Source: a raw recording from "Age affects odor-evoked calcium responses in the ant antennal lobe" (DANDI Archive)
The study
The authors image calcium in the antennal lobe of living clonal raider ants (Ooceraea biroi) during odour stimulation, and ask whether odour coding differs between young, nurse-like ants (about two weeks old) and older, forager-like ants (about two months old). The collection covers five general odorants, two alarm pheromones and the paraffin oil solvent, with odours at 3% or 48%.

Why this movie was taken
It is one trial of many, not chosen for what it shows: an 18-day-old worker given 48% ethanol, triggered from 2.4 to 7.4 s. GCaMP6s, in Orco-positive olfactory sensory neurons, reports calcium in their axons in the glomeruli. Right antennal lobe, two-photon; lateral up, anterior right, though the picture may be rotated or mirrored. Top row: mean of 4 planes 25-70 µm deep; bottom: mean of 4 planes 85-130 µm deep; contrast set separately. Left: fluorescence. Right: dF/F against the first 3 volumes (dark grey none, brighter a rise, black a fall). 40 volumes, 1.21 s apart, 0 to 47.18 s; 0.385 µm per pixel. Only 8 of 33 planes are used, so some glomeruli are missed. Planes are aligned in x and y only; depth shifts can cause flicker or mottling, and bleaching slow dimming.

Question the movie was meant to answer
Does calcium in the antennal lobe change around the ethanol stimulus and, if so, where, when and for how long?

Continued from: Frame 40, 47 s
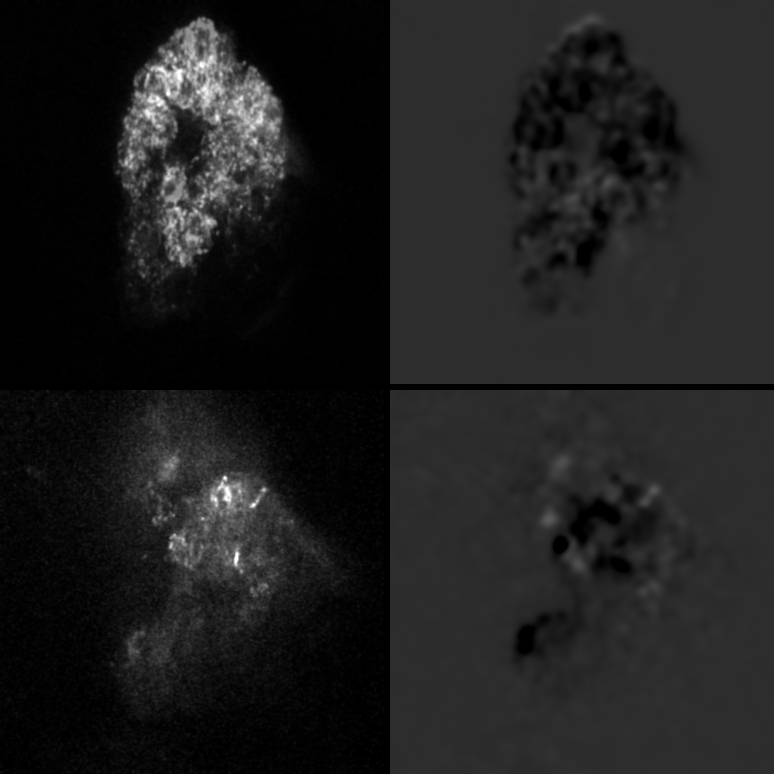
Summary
Olfactory sensory neurons turn odorant binding at Orco-containing receptors into spikes, which load their axon terminals with calcium. In insects generally, neurons sharing a receptor converge on one glomerulus, so an odour response should fill glomeruli and then decay. Here a weak change of that kind probably occurred. From 0 to 2 s the terminals rested. During the trigger (2.4-7.4 s) the shallower shell first dimmed by about 5%; between 5 and 6 s its lateral part began a rise of about 10 percentage points, which peaked at 7-8 s and was largely gone by 10 s. A compact spot on the anterior flank rose over the same volumes to about 24% and decayed by about 16 s. A deep anteromedial patch was raised from 5 to 8 s, gone by 11 s, then came and went without odour from 17 s on. From 19 s the texture of the lobe departed from baseline, and by 47 s most shallower terminals and the small deep cluster were below baseline. Depth movement probably caused most of the later changes, with bleaching contributing.

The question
Probably yes, weakly. Calcium rose around the ethanol stimulus in the lateral shallower terminals and in one compact anterior spot, starting 2.4-3.6 s after the trigger, peaking near its end and lasting about 4 s in the lateral shell and 8-10 s in the spot. This was the largest such rise in the lateral shell in the whole recording, and its fine texture did not change with it, which argues against a depth shift. Outside this movie, the lateral shell rose at the same moment in a repeat ethanol trial in this ant and, more strongly, in two other young ants, but not with 3-hexanone in this ant or 3% ethylpyrazine in an older one. The evidence remains limited: the rise is small, no single lateral glomerulus stands out, and the lobe was also moving. The deep anteromedial patch first rose with the odour but returned repeatedly without it and did not rise in the repeat trial; the posterior edge spot began before ethanol could act. Neither is good evidence of a response. No odour-off response was visible. Responses in unsampled glomeruli or Orco-negative neurons cannot be excluded.

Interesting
1. Several glomeruli have bright rims and darker centres, including one beside the shallower core throughout. Sensory terminals may occupy mainly the glomerular rind, leaving the centre to other neurites. Fairly likely; co-label sensory axons, projection neurons and synapses, then image at high resolution.

2. Beside the posterior edge spot, as it darkens, the deep terminals show a rise that starts at about 29 s, holds from 38 to 44 s and then softens; by 47 s a textured, glomerulus-sized patch is visible there. Tissue displacement is likeliest; spontaneous firing is possible but low confidence. Record full volumes without odour, using a calcium-insensitive red marker and three-dimensional registration; real activity would change only the GCaMP signal.

3. The lateral shell responded to ethanol in step with the odour in three ants, although far more weakly in this one. Sensitivity, vapour delivery or imaging depth could explain the difference; repeat ethanol and paraffin oil trials with three-dimensional registration would show whether the same glomeruli respond and how strongly.

4. A few deep rods and spots stay far brighter than neighbouring terminals, including a rod inside the main cluster from 0 to 47 s. They could be axon bundles, strongly expressing or calcium-loaded axons, or autofluorescence. Identity uncertain; trace them in a structural stack and compare with unlabelled ants.

